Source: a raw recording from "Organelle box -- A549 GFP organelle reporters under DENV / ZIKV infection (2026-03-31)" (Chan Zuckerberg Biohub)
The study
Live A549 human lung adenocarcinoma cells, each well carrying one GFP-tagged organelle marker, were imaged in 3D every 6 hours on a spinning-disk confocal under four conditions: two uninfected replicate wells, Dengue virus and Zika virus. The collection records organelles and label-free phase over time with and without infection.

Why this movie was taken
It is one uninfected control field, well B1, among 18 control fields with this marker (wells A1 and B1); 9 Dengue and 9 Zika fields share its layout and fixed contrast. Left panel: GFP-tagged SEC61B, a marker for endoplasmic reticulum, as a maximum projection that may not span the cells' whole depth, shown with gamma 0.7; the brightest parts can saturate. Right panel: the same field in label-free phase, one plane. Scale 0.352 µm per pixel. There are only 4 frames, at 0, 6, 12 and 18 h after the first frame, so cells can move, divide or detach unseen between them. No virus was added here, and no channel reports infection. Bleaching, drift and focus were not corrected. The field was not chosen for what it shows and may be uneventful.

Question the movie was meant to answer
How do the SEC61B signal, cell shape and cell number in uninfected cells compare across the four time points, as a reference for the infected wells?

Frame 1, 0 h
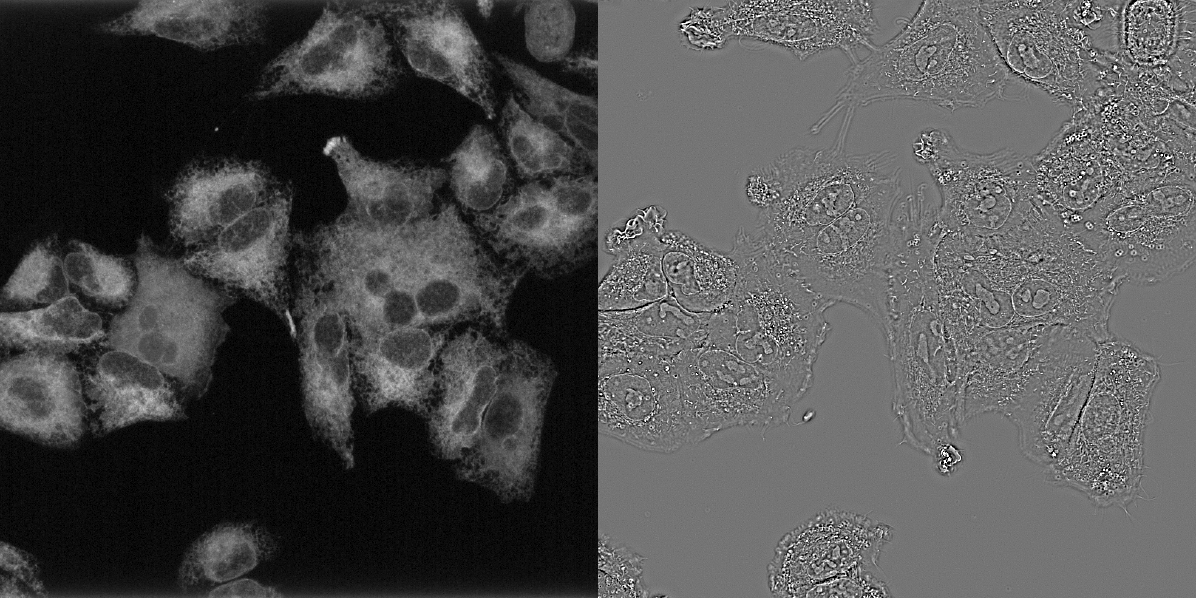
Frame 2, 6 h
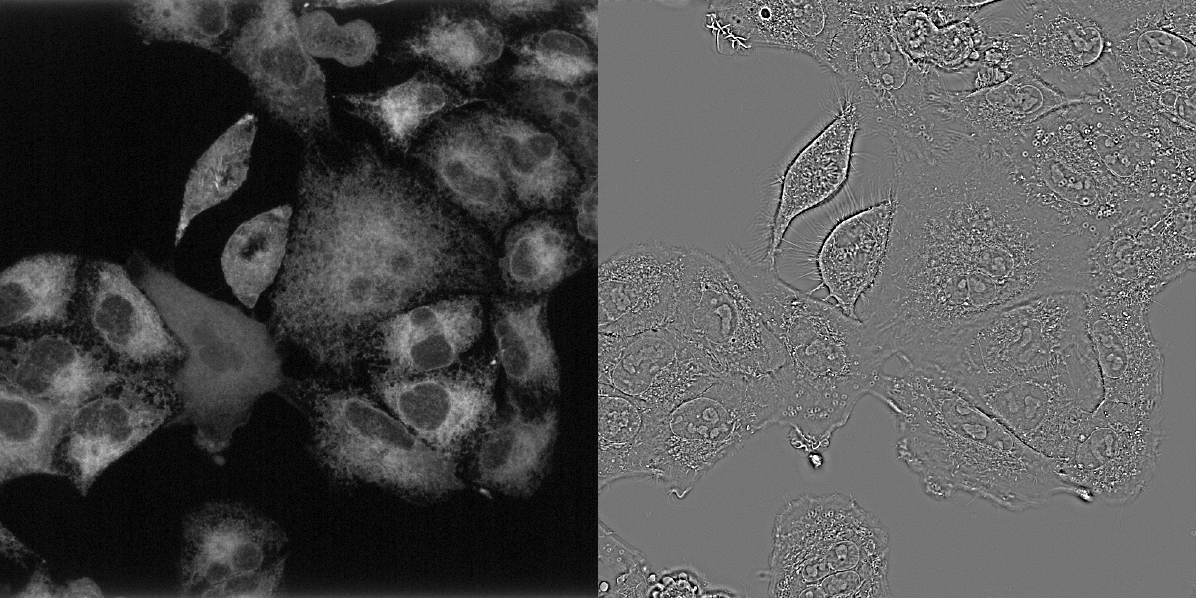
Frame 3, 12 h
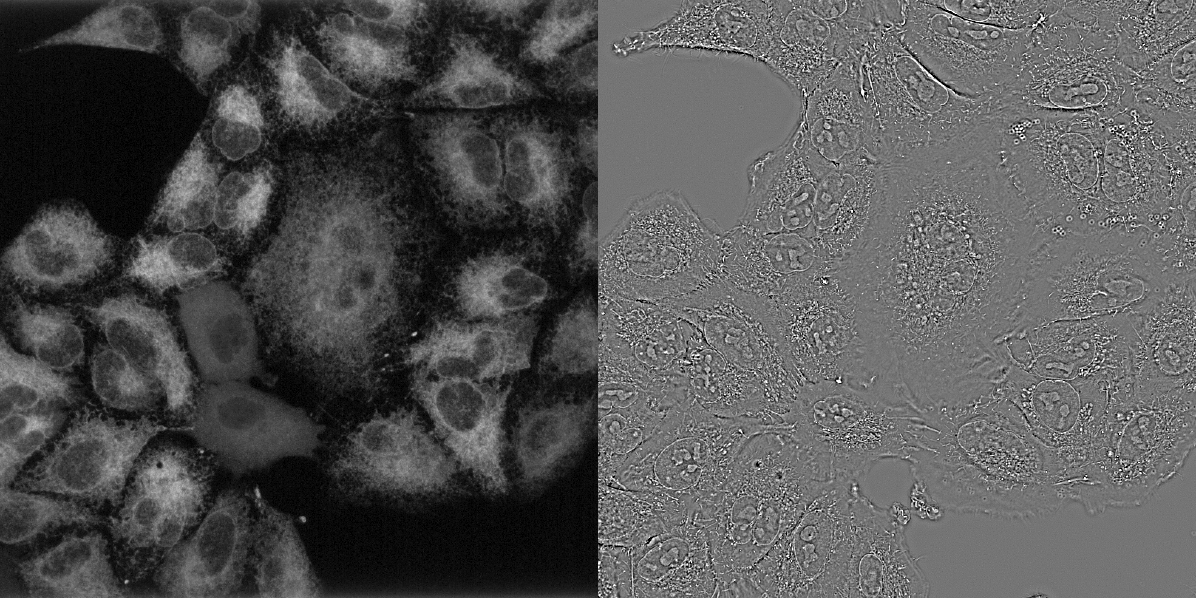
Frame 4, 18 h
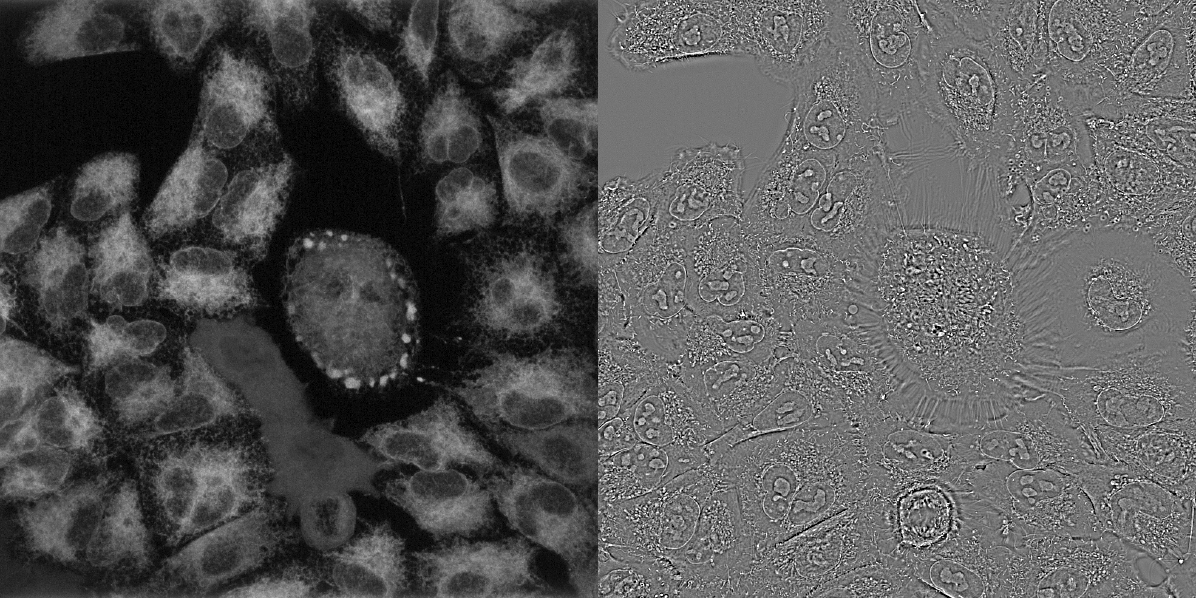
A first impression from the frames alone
A giant cell halves its footprint and gathers SEC61B into bright clumps at its rim. The frames show this cell broad with open, lacy ER at 12 h. At 18 h it covers about half the area (about 4,300 to 2,100 µm²), is ringed by anchored retraction fibres, and has many bright, rounded SEC61B clumps confined to the margin, mostly along its lower and right side. The other probable mitotic cells, namely the two narrow cells at 6 h and the rounded lower cell at 18 h, have no such clumps. The clumps are therefore not an automatic result of mitotic ER remodelling at the stages sampled. Inference: an unusually wide peripheral network may collapse into dense sheets or whorls when a very flat cell retracts. Alternatives are aggregates or stacked ER of the tagged protein, or a stress contraction. This matters for the infected wells because bright ER foci occur here without added virus.

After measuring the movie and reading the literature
Some rounded uninfected cells show bright ER clumps
A giant uninfected lung-cancer cell, apparently starting to divide, shrank to about half its area with bright clumps of an endoplasmic reticulum marker around its edge, and 3 of 8 apparently dividing control cells, this one included, had such clumps.

A giant, probably multinucleate A549 cell in an uninfected well is flat with lacy ER at 12 h. At 18 h it covers about half the area (4,371 to 2,131 µm², hand outlines), inside a ring of retraction fibres, with about 11 bright, unsaturated SEC61B clumps within 3 µm of its margin. The observation holds. The rim ring is one cell.

The tests that would settle the cause cannot be run here: there is no DNA marker, second ER marker, z-stack or frame between 12 and 18 h. Stage and mechanism are therefore inferred. The maximum projection can stack ER in a thick rounded cell, so clump density and shape are uncertain; it is unlikely to create the clumps, because five other rounded cells under the same projection have none.

The reader argued that mitosis alone does not explain the clumps, since other dividing cells in the field lack them. More movies partly agree and partly change this. By eye, 3 of 8 control cells that look mitotic before anaphase have clumps: the giant, one in another field of the same well, and one cut by the image edge in the other control well. Their top-hat contrast is 2.4-3.05, against 0.94-1.75 in the other five and 0.85-1.59 in eight interphase regions. Other measures separate them less well: percentile ratios overlap with hand outlines and blob counts overlap. In the giant, nuclear outlines disappear by 18 h and two ER-poor zones flank a bright bar, as expected early in mitosis. Clumps are not seen six hours later at the two sites with a later frame, although identity between frames is inferred.

The best account is an ER condensation that accompanies mitotic rounding in some cells. That a wide, flat starting shape causes it remains untested: two of three clumped cells were very large, but narrow mitotic cells with broad fibre fields had none, and in the second cell the large clumps lie 6-10 µm inside the edge, not at it. Tag-driven organised ER remains possible.

In the one Dengue and one Zika movie opened, foci are mostly perinuclear and in interphase cells. A count of ER foci in this dataset should treat rounded cells separately.

The record reports none of this. The nearest paper opened, PMC13337110, shows sheet ER moving to the periphery in early mitosis. What may be new is discrete clumps in 3 of 8 such cells; the literature search covered open papers only and read passages, not full texts.

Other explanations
1) Mechanical packing of the peripheral network by retraction, without need for mitosis (about 20%; it may also set the rim position). For: rim position, fibres; SEC61B is bright at narrow retracting tips. Against: interior clumps in the second cell; nuclear structure lost in the giant one. Untested without time resolution. 2) Aggregates or organised smooth ER caused by the GFP tag (about 30% as the nature of the clumps; compatible with the main account). For: overexpressed ER-membrane proteins can form such structures (PMC8430881, abstract). Against: not visible at earlier frames; this cell's median signal is not high (0.16-0.17). Not excluded. 3) Stress or dying contraction (about 10%): no blebbing or fragmentation, but no later frame for the giant cell. 4) Imaging or display artefact, debris or neighbour (about 3%): unsaturated, neighbours in the same frame are normal. Projection can stack ER of a thicker, rounded cell or miss part of its depth, so clump shape, number and real density are uncertain; five other rounded cells under the same projection show no clumps. 5) Unnoticed infection (about 2%): uninfected wells and a different pattern from infected fields.

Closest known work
Nearest: PMC13337110 (opened, passages): at mitotic entry sheet-type ER proteins move away from centrosomes to the periphery while tubular ones gather at centrosomes. Same: mitotic ER redistribution. Differs: no discrete micrometre clumps or giant cell in the passages read. PMC9066052 (opened, passages): GFP-Sec61β is excluded from the spindle zone and dense outside; misaligned chromosomes are ensheathed by several ER layers. Same: ER-free zone and dense mitotic ER. Differs: no rim clumps in the passages read. PMC4910015 (opened, passages): caveolin-1 gathers at the retracting cortex at the base of retraction fibres; similar place, different membrane. PMC12244557 (opened, passages): discrete ER-plasma membrane clusters in mitotic cells, with an inducible LBR probe; Sec61β shows no gross change. PMC10754076 (opened, passages): ER clusters in Zika-infected cells; differs in cause and position. PMC8430881 (abstract only): organised smooth ER by overexpression. PMC8026990 (abstract only): Sec61-containing ER whorls under ER stress. Left as new: micrometre SEC61B clumps in 3 of 8 mitotic-looking control cells, and one giant cell with a rim ring.

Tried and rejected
Against or weakening the reading: (a) 5 of 8 mitotic-looking control cells lack clumps. (b) The 99.5th-percentile/median ratio separates 3 clumped (2.8-3.6) from 11 other rounded or just-divided cells (1.6-2.1) with threshold masks, but not with hand ellipses, where cells without clumps reach 2.55 (narrow mitotic), 2.61 (interphase) and 3.37 (spread cell at the edge, ellipse includes background); the top-hat maximum separates them better but 1.75 (narrow mitotic) is close to 2.38. (c) Top-hat blob counts do not separate: up to 6 in interphase cells against 14, 5 and 2 in clumped cells. (d) The strict filter finds only 1 of 3 large clumps in the second cell and 2 in the third, and also 5 hits of 16-38 px outside these three cells in 16 control frames (4 inspected: protrusion tips or cell borders), which overlap the giant's smallest hits in size. (e) Total signal in the giant cell's outline fell (4,453 to 2,804, projection, arbitrary units), so conserved or pure redistribution is not shown. (f) Narrow cells without clumps also had broad fibre fields. (g) Interphase perinuclear bright spots exist in uninfected1_8. Automatic areas at 0-12 h merged with neighbours; the rounded cell at 18 h failed segmentation in a check and was remeasured in a check (0.94, no clumps). The first loose blob detector fired everywhere.

